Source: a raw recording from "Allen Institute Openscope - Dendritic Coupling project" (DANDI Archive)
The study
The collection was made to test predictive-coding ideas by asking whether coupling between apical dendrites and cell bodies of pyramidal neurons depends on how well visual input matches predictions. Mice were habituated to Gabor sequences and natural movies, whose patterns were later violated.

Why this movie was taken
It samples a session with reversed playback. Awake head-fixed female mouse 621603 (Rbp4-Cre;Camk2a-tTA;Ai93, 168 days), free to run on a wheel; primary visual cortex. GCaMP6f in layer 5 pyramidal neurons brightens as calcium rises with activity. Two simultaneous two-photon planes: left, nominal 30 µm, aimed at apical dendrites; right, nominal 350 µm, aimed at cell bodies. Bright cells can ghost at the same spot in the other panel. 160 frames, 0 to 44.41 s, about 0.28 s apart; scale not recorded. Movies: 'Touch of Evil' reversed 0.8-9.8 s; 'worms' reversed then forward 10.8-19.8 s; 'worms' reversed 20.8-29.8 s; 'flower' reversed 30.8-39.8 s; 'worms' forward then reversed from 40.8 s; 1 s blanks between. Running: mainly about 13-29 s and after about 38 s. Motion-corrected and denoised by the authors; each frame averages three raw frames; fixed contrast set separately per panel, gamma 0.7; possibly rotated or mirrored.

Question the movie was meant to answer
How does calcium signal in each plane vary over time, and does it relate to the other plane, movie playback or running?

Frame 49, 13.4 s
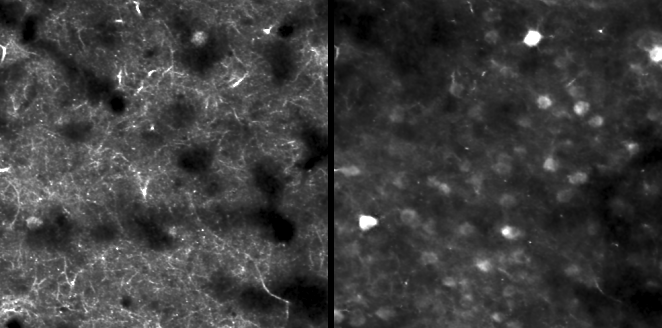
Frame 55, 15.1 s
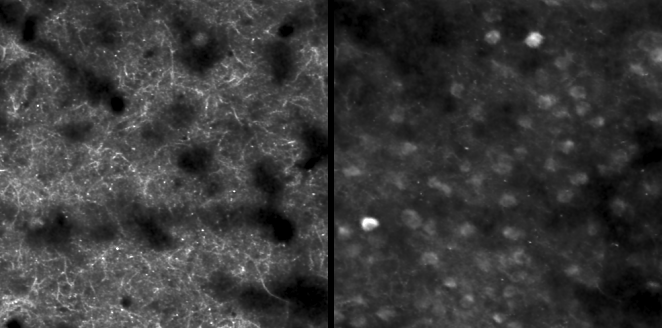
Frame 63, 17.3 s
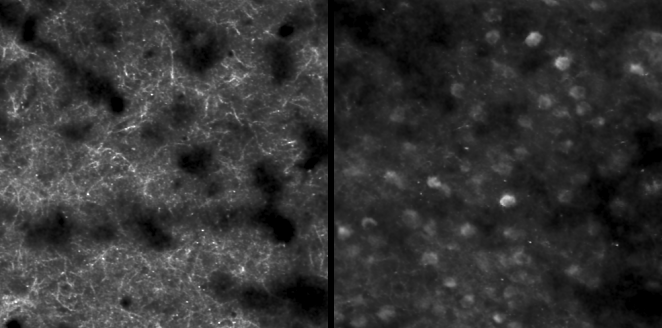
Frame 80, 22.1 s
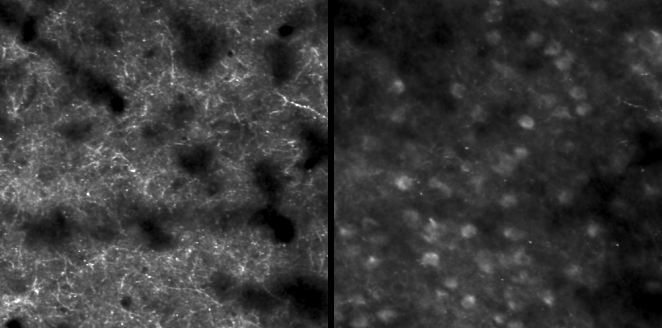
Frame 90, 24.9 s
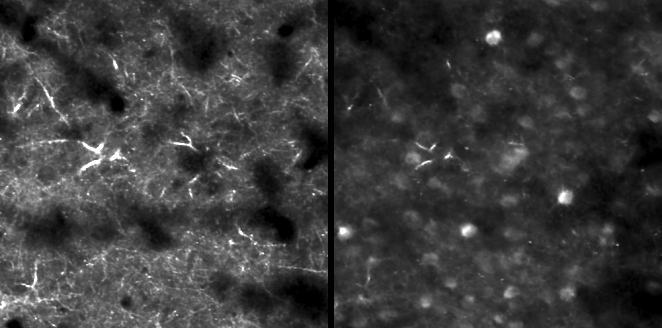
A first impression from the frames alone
The same layer 5 ensemble seems to return at both running-onset volleys, 26 s apart and during different films. Seen: at 13.4-13.7 s the upper soma, the upper-edge soma and at least three clustered neighbours are bright. At 39.7 s somata at matching positions are bright together again. Several tuft branches also sit at similar places in both volleys: by the upper border, near the upper edge-side vessel, and at the margin of the horizontal gap. The earlier notes describe these volleys separately and stress turnover. The films differ ('worms' reversed about 3 s in, 'flower' reversed about 9 s in), whereas both volleys come soon after running starts. The volley at 24.9 s, during faster running, mostly recruits other somata. Inference: a specific group may be tied to the rest-to-run transition rather than to running in general. Two members (the upper soma and one of the adjacent pair) also fire at 36.6 s at rest, so the group could be generally excitable, or could engage before movement. With only two onsets, and matching done by eye, chance overlap is possible.

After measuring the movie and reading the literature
Cells shared by two running starts, not specific
Eight of 91 deep-layer visual cortex cells brightened at both moments when a mouse began to run, but five of those eight also fired at rest, and a burst at rest shared just as many cells with the first start, so a special running-start group is not supported.

First, what counts against the idea. A true onset group should be absent from volleys at rest. It is not: a rest window at 34.9-36.9 s shares 9 of its 17 active cells with the first onset, while the two onsets share 8 (the rest window is longer). In equal bins the two comparisons are equally strong, p=0.037 and 0.042. Five of the eight shared somata also fire at rest, and only one, the edge soma, fires at the two onsets alone. The reader named equal recurrence away from movement as a refutation, and that is met.

The cells themselves are real and correctly matched. The upper soma, the edge soma and three cluster members, 5 of 5 named, rise at 13.1-13.4 and 39.7 s, and none takes part in the 25 s volley. Of 91 soma-sized regions, 22 rise in the first volley, 16 in the second and 8 in both, against 4.4 expected from rates and volley sizes; p is 0.012-0.22 and below 0.05 in 3 of 8 settings. Most cells turn over.

In the tuft plane four branches flash at both onsets with one time course (r 0.77-0.93) resembling the edge soma's. Only two pass a strict two-events-only test. Single layer 5 neurons show tuft-wide correlated signals coupled to the soma, so these may be one neuron. Vessel-margin branches return 0.8-1.1 s later, and the branches by the horizontal gap are different ones. Overall tuft overlap is at chance (16 against 13.5, p=0.24). Exclusive two-event regions do exceed a shuffle (p=0.010 and 0.033), but they are not independent, and the window pair 13.4/35.8 s scores similarly.

Could processing produce it? The authors' denoising and three-frame averaging blur timing to about 0.3 s, so lead or lag against running cannot be resolved, and wheel speed is given only in 2.2 s means. Clipping hides the upper soma's true peaks. The panels are single optical planes, not projections, and shifts at the volleys are at most 0.5 px, so none of these would create matching cells. The 44 s excerpt is the real limit: two onsets, chosen after viewing.

Best reading (inference): a pool of generally active or arousal-modulated cells joins some volleys, at rest or near running onset. Nearest opened paper: PMC11281783, layer 5 responses at locomotion onset; stable locomotion modulation of single V1 cells is also known. What remains new is a hint from one soma and one branch group. Cause is untested. Alignment to every onset in the full session, with pupil and native wheel speed, is needed and could not be run; no other opened movie offers two usable onsets.

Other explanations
- Small onset-specific group (about 12%). For: edge soma, matching branches, near absence at 25 s. Against: 1 of 8 shared somata is exclusive; two events only; residual image shift (my movement proxy) starts 0.6-0.9 s after the first volley begins but about 1 s before the second.
- Chance overlap alone (about 15%). For: p 0.012-0.22; pair chosen after viewing; 6 of 253 bin pairs had smaller p. Against: several shared cells are otherwise sparse.
- Visual drive (about 5%). Different films; if the reversed half of the first 'worms' film matches the later reversed showing (assumed), the same phase falls near 23.1 s, with no similar volley. One trial each.
- Focus, motion or processing artefact (about 3%). Shifts are at most 0.5 px; shifts near 1 px at 40.5-42 s bring no similar set; cells decay separately.
- Tuft as independent evidence: rejected as such. The four branches share one time course and may be one neuron or a few; two-event correlations cannot settle which.

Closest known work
Nearest:
- PMC11281783 (opened, passages). V1 activity rises at locomotion onset; time to first L5 response is measured. Differs: averages over many onsets; no repeat of an identified set in the passages read.

Others:
- PMC5289925 (opened, passages). Single V1 excitatory cells keep a characteristic locomotion correlation over 14 days. Not onset-specific.
- PMC8376248 (opened, passages). V1 L2/3 ensembles recur, measured by Jaccard overlap. L2/3, not tied to run onset.
- PMC10997332 (opened, passages). Locomotion-onset responses by cell type, widefield, no single cells.
- PMC6974354 (opened, passages). Tuft signals within one L5 neuron are highly correlated and coupled to the soma, as the co-flashing branches would be if from one neuron.
- PMC11888233, PMC6565743 (not opened, abstracts). Locomotion-modulated cells in V1 L2/3; L5 running activity in barrel cortex.

Left as new: only an unproven hint that one soma and one branch group favour onsets.

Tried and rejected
- Hypergeometric overlap, 65 ROIs (8 shared, 3.9 expected, p=0.010): ignores unequal cell rates and counted a neighbour pair as shared.
- Frame pattern correlation: soma value dominated by the persistent upper soma. In the tuft, 13.1-13.7 s frames are the closest to 39.7 s, but only at r=0.16-0.20.
- Seed correlation to assign branches to the edge soma: one large event lights up most branches of volley 1.
- Exclusive two-event count: positive for tuft, but branches are not independent and some listed ones fired mainly in one volley.
- 15984286: 711 noisy ROIs, little power.

